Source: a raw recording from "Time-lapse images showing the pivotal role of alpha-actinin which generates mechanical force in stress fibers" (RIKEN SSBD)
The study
The authors reduce the actin crosslinker alpha-actinin in mouse C2C12 myoblasts with an shRNA against all four isoforms (a knockdown, not a knockout) and compare them with cells expressing a non-targeting shRNA. The collection includes confocal time-lapse of stress fibers, FRAP of GFP-actin, and migration movies on glass or soft gel.

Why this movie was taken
It is one of several recordings in a single-cell migration assay comparing knockdown and control cells on stiff and soft substrates. Here, live knockdown cells were seeded sparsely on a fibronectin-coated 2.3 kPa polyacrylamide gel and grown overnight. Grey is phase contrast (37 C, 5% CO2), with no fluorescence, so actin and alpha-actinin are not seen. Single panel, 25 frames, 10 min apart, 0 to 240 min; 0.441 µm per pixel, field 353 x 265 µm. No stimulus or drug is recorded. One focal plane of seven (2 µm apart) is shown throughout. Contrast is fixed, bright halos can clip, and drift is not corrected. Stationary blurred rings or shading are probably out-of-focus material or optics, and whole-field brightness changes are probably instrumental (both inferred). The recording was not chosen for what it shows and may be uneventful.

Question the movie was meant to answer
How do alpha-actinin knockdown cells on a soft gel move and change shape, if at all, over four hours?

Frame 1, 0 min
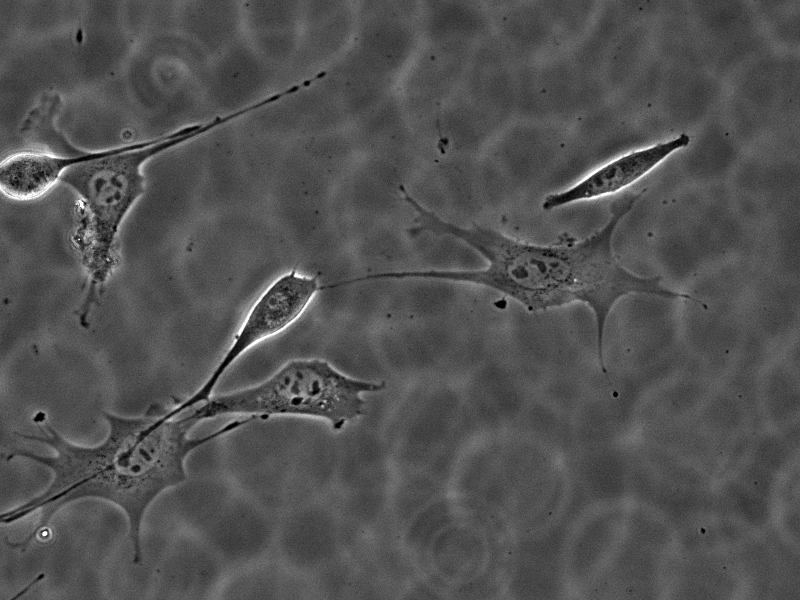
These C2C12 myoblasts, the proliferating precursors of muscle fibres, are crawling cells that hold a soft fibronectin gel through integrin adhesions. In such cells, actin polymerisation normally pushes the front out while myosin II pulls on crosslinked actin bundles, loading the adhesions and eventually freeing the rear. Alpha-actinin ties those filaments together and helps link them to adhesions. The experiment asks how cells depleted of it move and hold their shape where a 2.3 kPa gel offers little resistance. Neither actin nor the degree of knockdown is visible here.

About seven cells are attached, in two broad states. Several are thinly spread and multipolar, with nucleoli clear in flat nuclei. Their margins curve inward between tapering arms, as expected of an edge under tension between anchored tips, so these cells probably still contract. Others are spindle- or teardrop-shaped and thicker, judging by their bright phase halos; the rounded cell at the field's edge could be weakly attached, retracting or nearing mitosis. Long, thin, beaded processes may be tails that failed to release or arms left behind by retraction. Some cells touch or overlap, so contact could also steer them. One flat cell carries granular, refractile material, perhaps debris or a dying neighbour. A single frame cannot reveal direction of travel.

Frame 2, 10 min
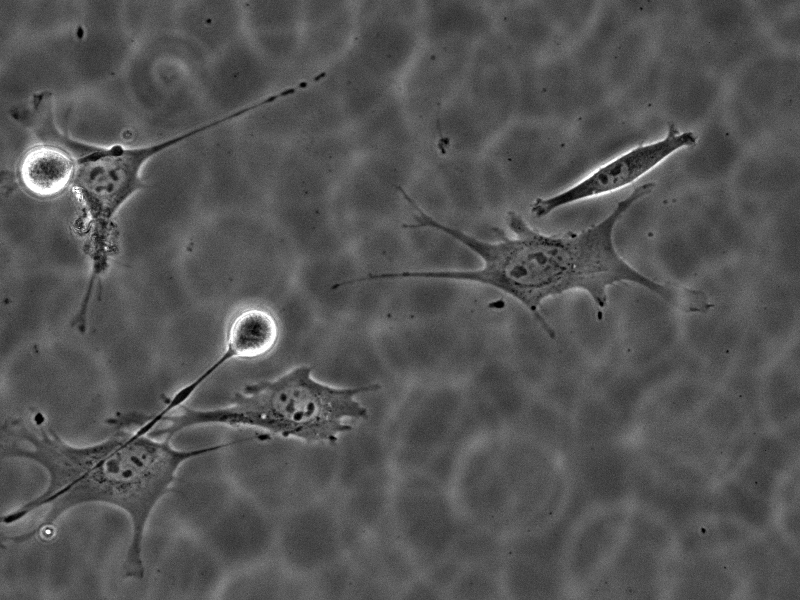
Two cells lose much of their spread hold on the gel and round up within ten minutes. The teardrop cell releases its broad end, and its body recoils roughly 15-20 µm along its tail into a bright sphere about 20 µm across. The tail remains anchored and now carries a swelling, probably cytoplasm gathered as it shortens. The rounded cell at the field's edge shifts inward while its process over the flat neighbour shrinks to a bulb-ended stub. Cortical myosin pulling against failing adhesions would explain both, but mitotic rounding is also possible; no chromosomes or cleavage can be made out, and death cannot be excluded.

The large multipolar cell instead remodels its arms and barely moves its nucleus. It withdraws one thin arm by about 35 µm, extends a new one nearby and broadens another tip, so protrusion and retraction both persist in this knockdown cell. Its long arm no longer reaches the teardrop cell; whether that contact affected release is unclear.

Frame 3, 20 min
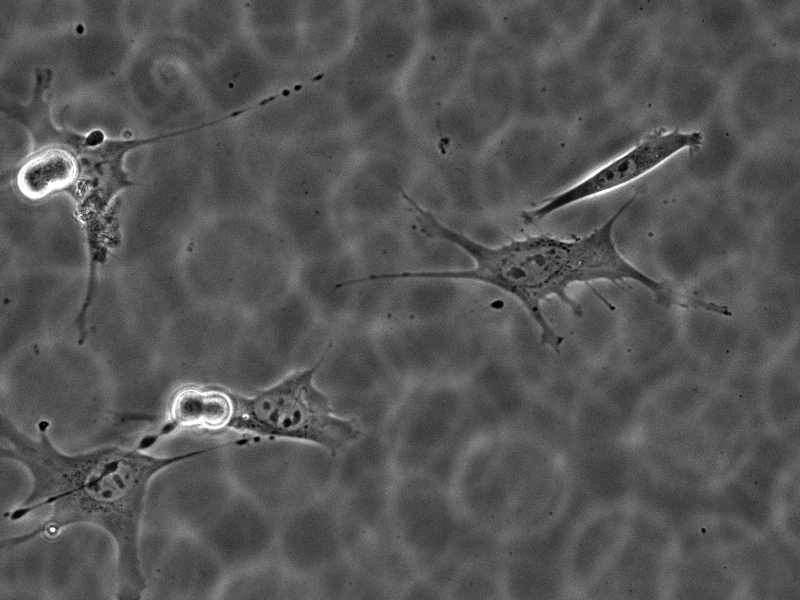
Both rounded cells are dividing, so mitotic rounding now explains their earlier loss of spreading better than failed adhesion or death. The former teardrop cell has a deep furrow between two nearly equal lobes, while the cell near the field's edge has lengthened to about 29 µm with only a shallow waist, so it is probably earlier in cytokinesis. An actomyosin ring is presumably tightening at each furrow. In other cells alpha-actinin is reported to restrain furrow ingression; here its depletion does not prevent furrowing, but speed cannot be judged without a control.

The teardrop cell also moved some 45 µm toward its anchored tail, which shortened and beaded. This looks like recoil along an adhesive tether that survived rounding, rather than crawling, and it brought the cell against a spread neighbour.

The large multipolar cell keeps its nucleus nearly in place while thinning one arm, lengthening another and putting out fine spikes, so its protrusions still do not add up to net travel.

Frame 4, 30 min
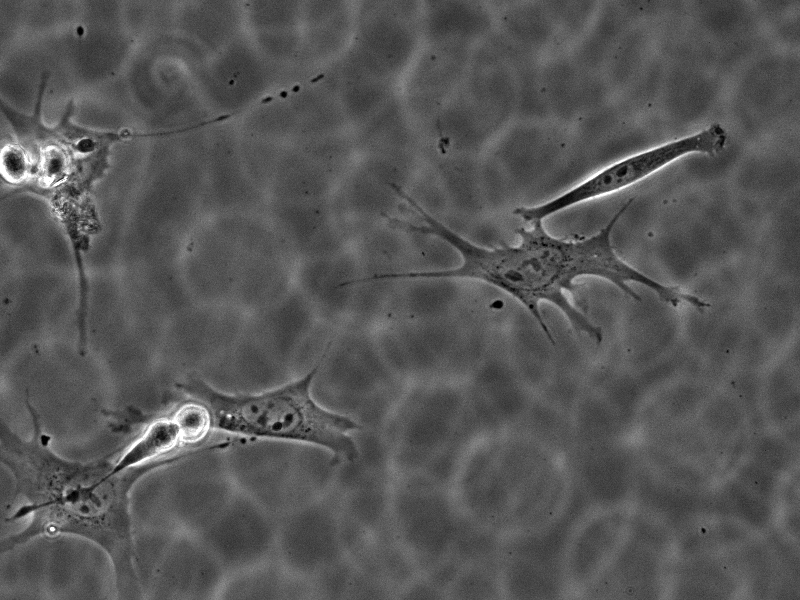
Both divisions have advanced. The cell near the field's edge goes from a shallow waist to two rounded daughters, centres about 18 µm apart, within ten minutes, so depletion does not stop its furrow closing this far. A small dark spot between them may be a midbody; complete separation cannot be confirmed.

The former teardrop cell's daughters still touch but already differ. The one attached to the old tail tapers into it and is flattening, while its sister stays round. The pair has shifted some 15 µm toward the anchor, but the flat cell beneath the tail moves its own nucleus about 13 µm the same way, so being carried by that cell, as well as recoil, could explain this step. In other cells, fibres kept through mitosis guide daughters as they respread (PMC7614879); this surviving tail probably gives one daughter ready adhesions.

The spindle cell lengthens by advancing its ruffled front about 10 µm and extending its rear slightly, its nucleus nearly still. The large multipolar cell sends a short protrusion to that rear, broadens one lower arm and withdraws another tip, again without clear travel.

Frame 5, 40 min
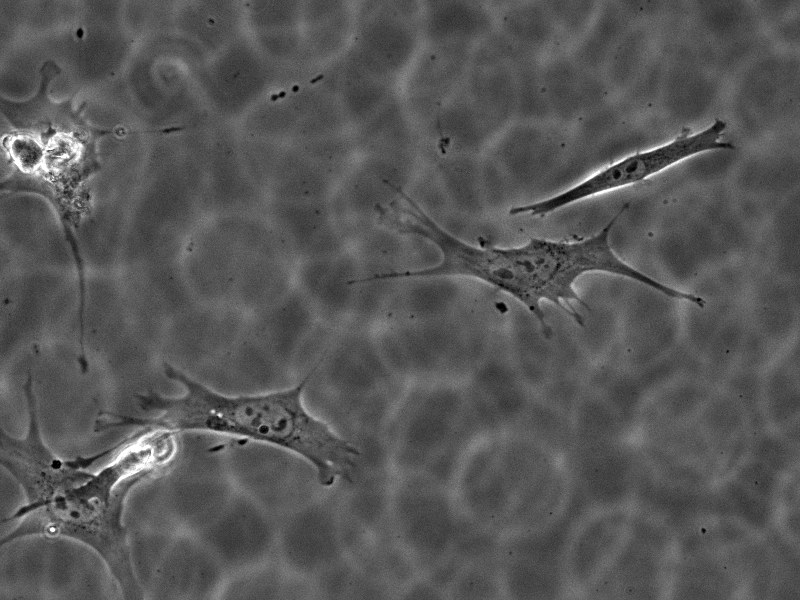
Both daughter pairs are leaving the rounded state: their smooth spheres become irregular, lower-halo bodies, as expected when mitotic cortical tension relaxes and adhesions rebuild. The former teardrop pair also shifts another 19 µm or so along its old tail, now over the flat neighbour, where the leading daughter flattens and a dark process extends beyond it. This supports the tail as a guide, though crawling may now add to recoil. Depletion does not prevent this early respreading.

Two thin arms shorten: one from the flat cell under the edge daughters withdraws about 23 µm, and one from the neighbour under the other pair disappears. Beads near their former tips stay on the gel, suggesting adhesive membrane fragments tore off when contraction outpaced adhesion release.

The spindle cell's nucleus advances about 5 µm while its front forks and its rear stays extended. The multipolar cell loses contact with that rear and withdraws lower arms, its nucleus nearly still. The cell the teardrop pair left behind now shows clear arms on its vacated side.

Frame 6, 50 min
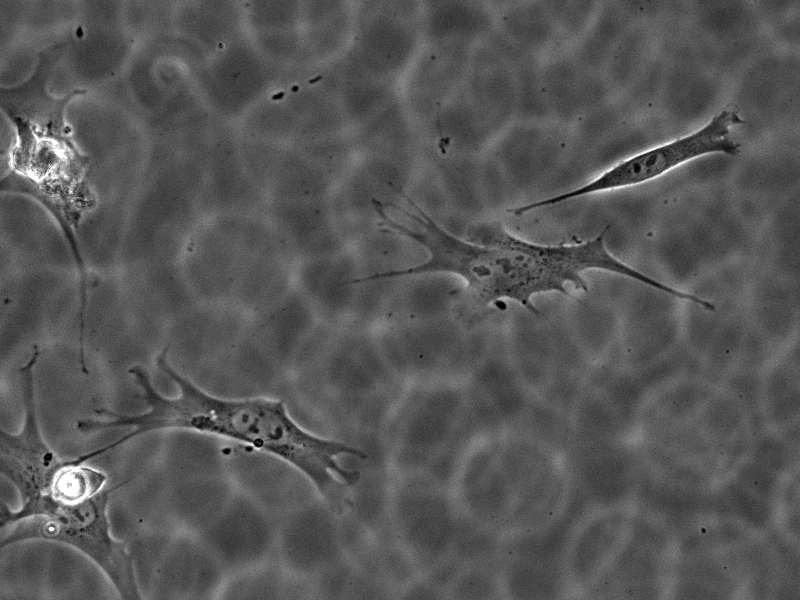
The former teardrop pair loses the spreading it had begun. Its elongated body shortens into a compact, bright mass over the flat neighbour, about 30 µm closer to its old anchor, and the dark flattened leading part disappears. Early adhesions probably gave way to cortical tension, perhaps because the pair lies on another cell rather than on fibronectin. Only one sphere with a pointed lobe is distinct, so the daughters may be stacked. My "early respreading" was therefore not stable. The edge daughters also crowd into one irregular mass, while the thin arm beside them is fully withdrawn.

The spindle cell now crawls more convincingly. Its nucleus advances about 10 µm behind a broader, ruffled front, while its rear stays anchored and thins as cell body is drawn out of it. The multipolar cell's nucleus also shifts about 10 µm, toward its two long arms, as faint lamellae spread beside it and its opposite arm holds. These knockdown cells can therefore move their bodies on the soft gel before releasing all anchors.

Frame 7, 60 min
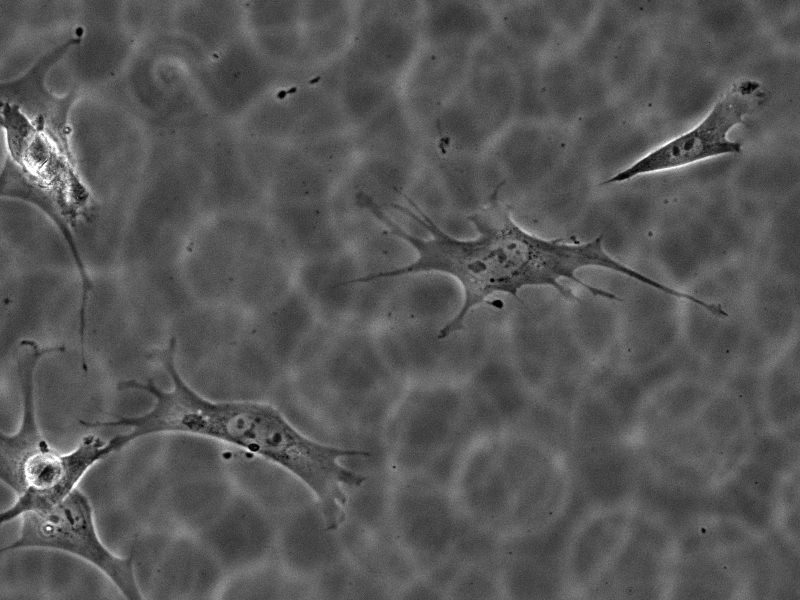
The spindle cell finally frees its rear, completing the crawling cycle it had been building. Its tail tip snaps forward about 43 µm, while its nucleus advances roughly 18 µm and its front widens between two tips. Myosin tension probably overcame the rear adhesions and drove stored stretch into forward motion. Thus alpha-actinin depletion does not prevent tail release here.

Both daughter pairs resume respreading, so the compact state at 50 min was a temporary setback. Beside the former teardrop pair's sphere, a dark, flattened body, probably one daughter, now stretches along the flat neighbour toward the next cell's arm; its sister stays round but with a weaker halo. The edge daughters extend flattened lobes in opposite directions from a still-thick centre, consistent with lower cortical tension and new adhesions.

The multipolar cell sends a new arm about 25 µm from its lower margin and lengthens another nearby, with its nucleus nearly still. Competing anchored arms probably still prevent the sustained polarity shown by the spindle cell.

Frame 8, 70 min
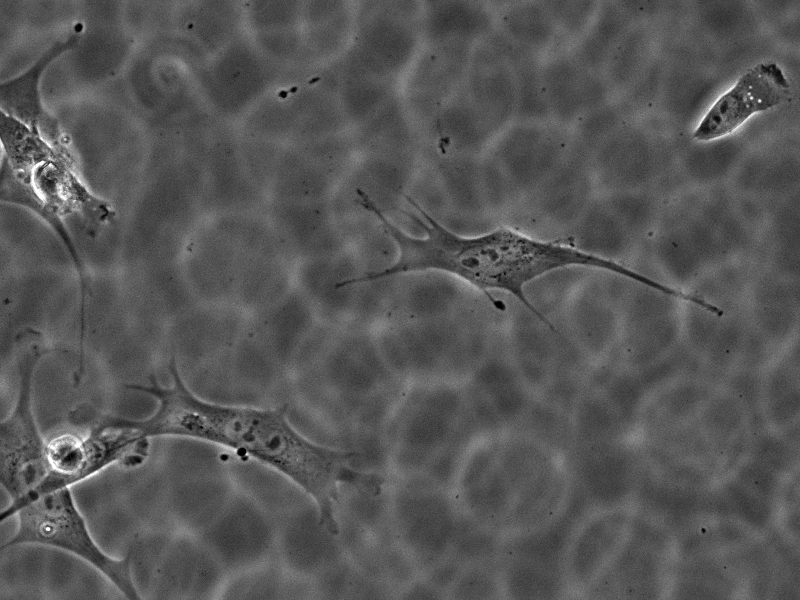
The spindle cell turns its tail release into a fast forward step. Its rear advances another 50 µm or so and its nucleus about 25 µm, but its front only about 13 µm, so the body shortens to a compact wedge behind one broad ruffled edge and the second front tip is absorbed. Contraction is outrunning protrusion here, even with alpha-actinin depleted. Refractile vesicles have appeared behind the front, possibly macropinosomes from ruffling.

The multipolar cell simplifies instead. It withdraws the lower arms it had just built and several fine spikes, leaving one new thin process below and a more bipolar outline. Its nucleus is still nearly stationary, so lost arms alone do not produce travel while opposing anchors hold.

Among the dividing pairs, the flattened former-teardrop daughter spreads some 25 µm farther along the neighbour's arm and pushes dark lobes past its edge toward the gel, while its sister stays round and is displaced with it. The edge daughters also flatten further, one extending a thin lamella. Post-mitotic respreading is thus progressing, but unequally between sisters.

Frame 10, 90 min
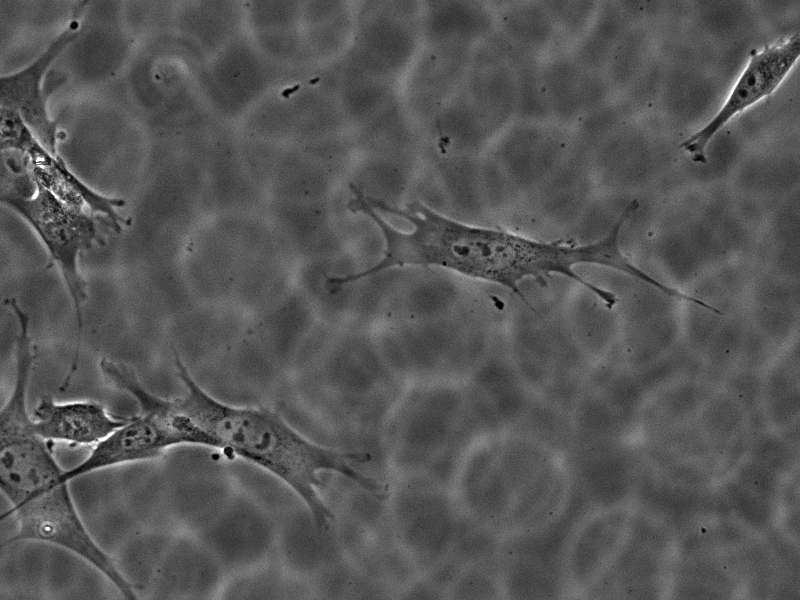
The second daughter of the former teardrop pair has now left the rounded state. Within ten minutes its sphere becomes a flat polygon, and by 90 min it is a spindle almost 50 µm long, its low centre held out between tapered ends. Its probable sister now shows a clear nucleus with several nucleoli, consistent with early G1, and has withdrawn the dark lobes it had pushed outward. This sister, the first to flatten, runs into a thin tail that crosses the flat cell on the same line as the mother's old tail, so it has probably inherited that anchor. A gap opens between the daughters, so they are separating. The edge daughters also lose their round profile by 90 min and put out finger-like projections. Alpha-actinin depletion thus does not prevent post-mitotic respreading here.

The spindle cell stretches again: its nucleus advances about 17 µm while its rear stays behind and broadens into a small ruffled foot. Renewed rear adhesion probably stores tension for another cycle, though the front has left view.

The multipolar cell builds two arms of roughly 25 µm by 90 min, one branching from its thinning long arm, while its nucleus hardly moves, consistent with competing anchors.

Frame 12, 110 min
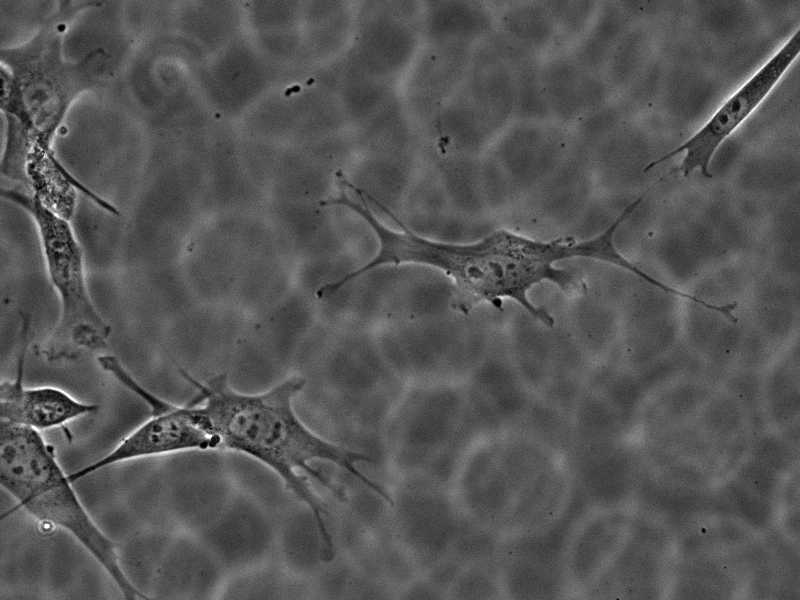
The spindle cell reverses: its nucleus moves back about 15 µm, following the old rear foot as that foot forks and sends a thin tip farther out. My idea that this foot was storing tension for another forward cycle now looks wrong; it is probably becoming a new front. The original front is out of view.

The former teardrop sisters separate as independent spread cells. Their nuclei go from roughly 26 to 50 µm apart, mostly in the last ten minutes. One becomes a teardrop facing away, while the other, still tethered by the old tail across the flat cell, draws against the second flat cell, the one the dividing pair met at 20 min.

In the edge cluster, a broad ruffled lamella advances about 35 µm by 100 min, then the body narrows and follows, leaving the refractile material behind. Protrusion leads translocation here, though overlap hides whether this is a daughter.

The multipolar cell withdraws its recent lower arm, then spreads ruffled lamella from that margin. Its nucleus shifts about 10 µm toward it while the long arms hold, suggesting a partial change in force balance.

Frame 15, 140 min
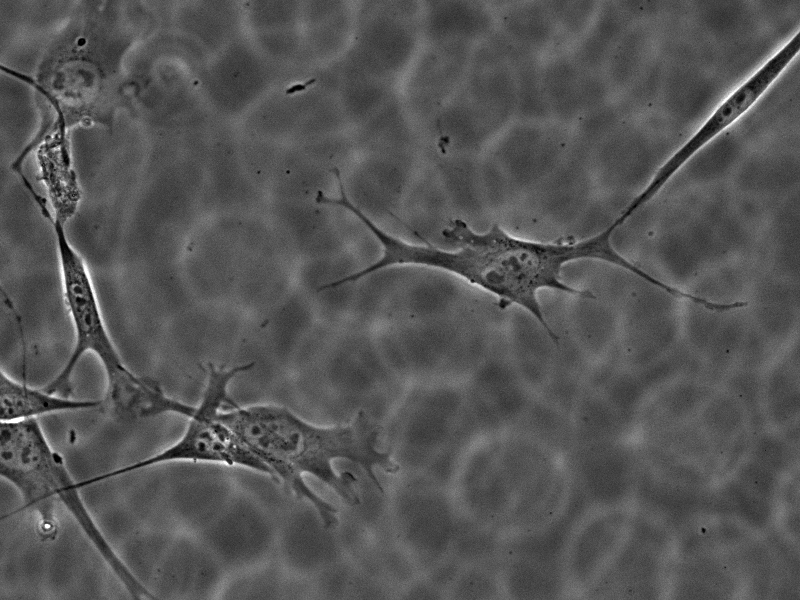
The cell from the edge cluster keeps crawling, now resolving two competing fronts. Its broad lamella collapses in the middle by 130 min, leaving a fork whose taut, arched edge suggests contraction between two adhesions. One branch then spreads along the arm of the second flat cell, and the nucleus follows about 28 µm in all while the rear thins but still reaches the refractile material. Contact probably biases its path.

The probable teardrop sisters separate to about 90 µm between nuclei: one crawls out toward the field's edge, the other moves over the second flat cell. Its old tail stretches rather than releases and still leaves the field where the mother's tail did, so the anchor made before division probably persists. That flat cell, from here the flat neighbour, broadens its far side into a ruffled, webbed front.

The spindle cell meets the multipolar cell's arm by 120 min, and its fork resolves into one long process, with its nucleus nearly still. Continuity here does not show fusion. The multipolar cell's lower lamella narrows into an arm about 25 µm long by 130 min, which then thins; its nucleus instead shifts about 10 µm toward the contacted side, perhaps pulled by that arm.

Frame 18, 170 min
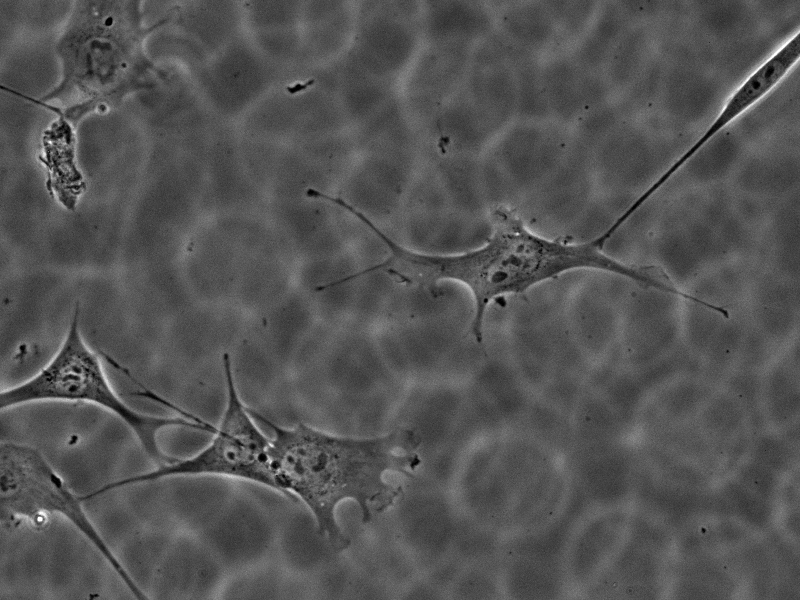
The cell from the edge cluster finally frees its rear, but this release moves it little. Its nucleus had already advanced about 28 µm by 150 min, then stalled as its tail thinned. Between 160 and 170 min the tail recoils some 40 µm, leaving the refractile material behind. Arms now hold the body between the neighbour and the field's edge, so opposing anchors probably absorb the released tension. A ring about 12 µm across in its lamella at 150 min, perhaps a circular ruffle, is gone by 160 min.

The teardrop sister over the flat neighbour also frees its long tail between 150 and 160 min, giving up the anchor that probably dated from before division. The shortened tip stays on the first flat cell. Its nucleus moves roughly 12 µm, alongside the neighbour's, whose ruffled, scalloped front pushes onto open gel.

The spindle cell's nucleus moves about 20 µm away from the multipolar cell, while its contacting process stays attached and thins. Its reversal toward that side was therefore temporary, correcting my idea of a new front. The multipolar cell replaces two lower arms with one on the other side of its nucleus, again without net travel.

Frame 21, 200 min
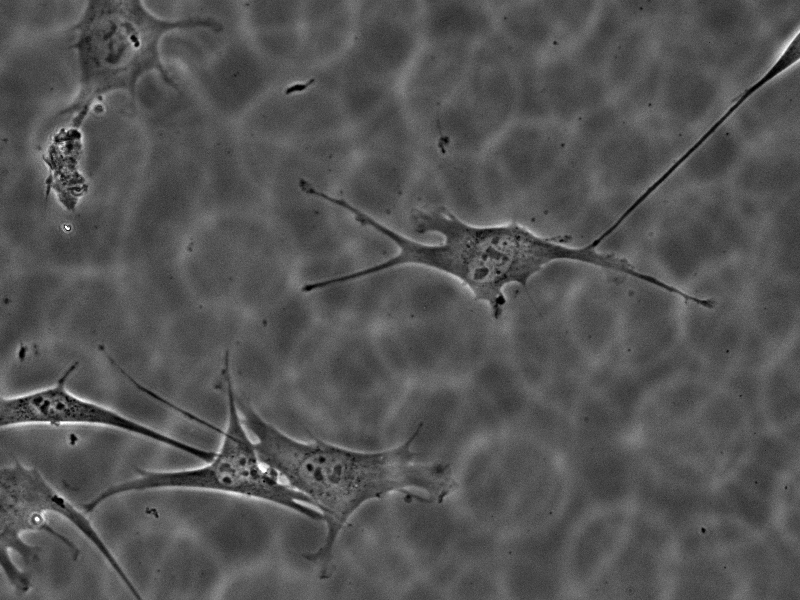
The edge-cluster cell simplifies into a spindle strung between two anchors. By 180 min its forked contact with the neighbour has merged into one process, which then straightens. The cell also loses most of its third arm, and its nucleus moves about 15 µm, first toward the line between the anchors and then, after 190 min, outward along that line. The two anchors thus set its axis, but their tension no longer balances.

The flat neighbour turns its scalloped front into two arms by 190 min. The outward one ruffles and advances about 15 µm, while the nucleus follows only 8 µm or so. By 200 min bright gaps open between this cell and the overlying teardrop sister, so they are beginning to part.

The spindle cell's nucleus leaves view as its thin process stays attached to the multipolar cell. That cell's nucleus nevertheless shifts about 10 µm away from the contact, mostly after 180 min, toward a thickened arm and new lamella. This weakens my idea that the contact pulls it.

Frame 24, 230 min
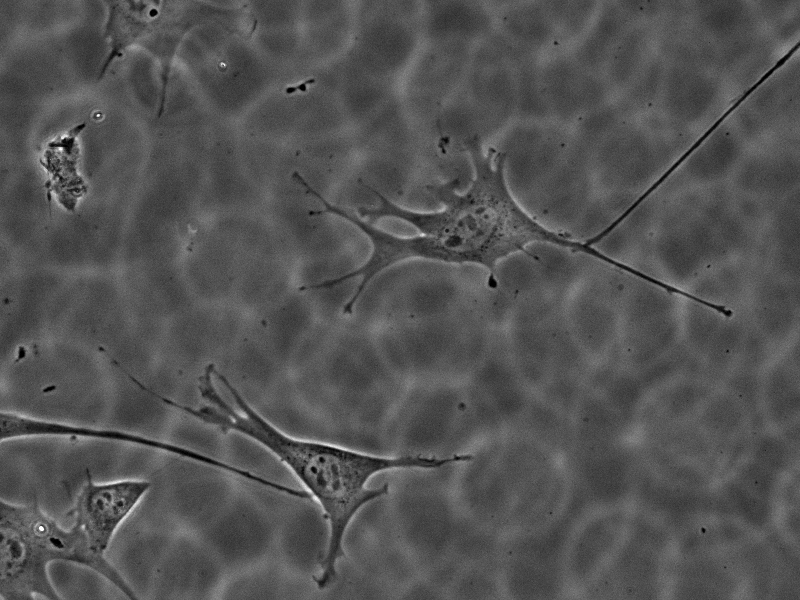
The overlying teardrop sister releases its hold on the flat neighbour and travels fast. Its nucleus barely moves until 210 min, then covers about 50 µm in 20 minutes, toward the first flat cell, where its own shortened tail had stayed attached. At 220 min its body is thick and bright-edged, with a broad lamella ahead, so rear recoil probably combines with traction from that front. It then compacts beside that cell. The flat neighbour's outward lamella reaches farther by 210 min, then thins to an arm; its nucleus stays nearly still, held by three remaining arms.

The edge-cluster cell moves out of view while its contacting process stretches but stays attached to that neighbour. Opposing anchors therefore did not stop its travel, as I had proposed. The cell attached to the refractile material also moves outward, thins that tether and frees it by 230 min.

The multipolar cell builds a ruffled lamella some 35 µm upward, its nucleus following about 16 µm while the side arms hold and branch. Protrusion there now outweighs, but does not release, its anchors.

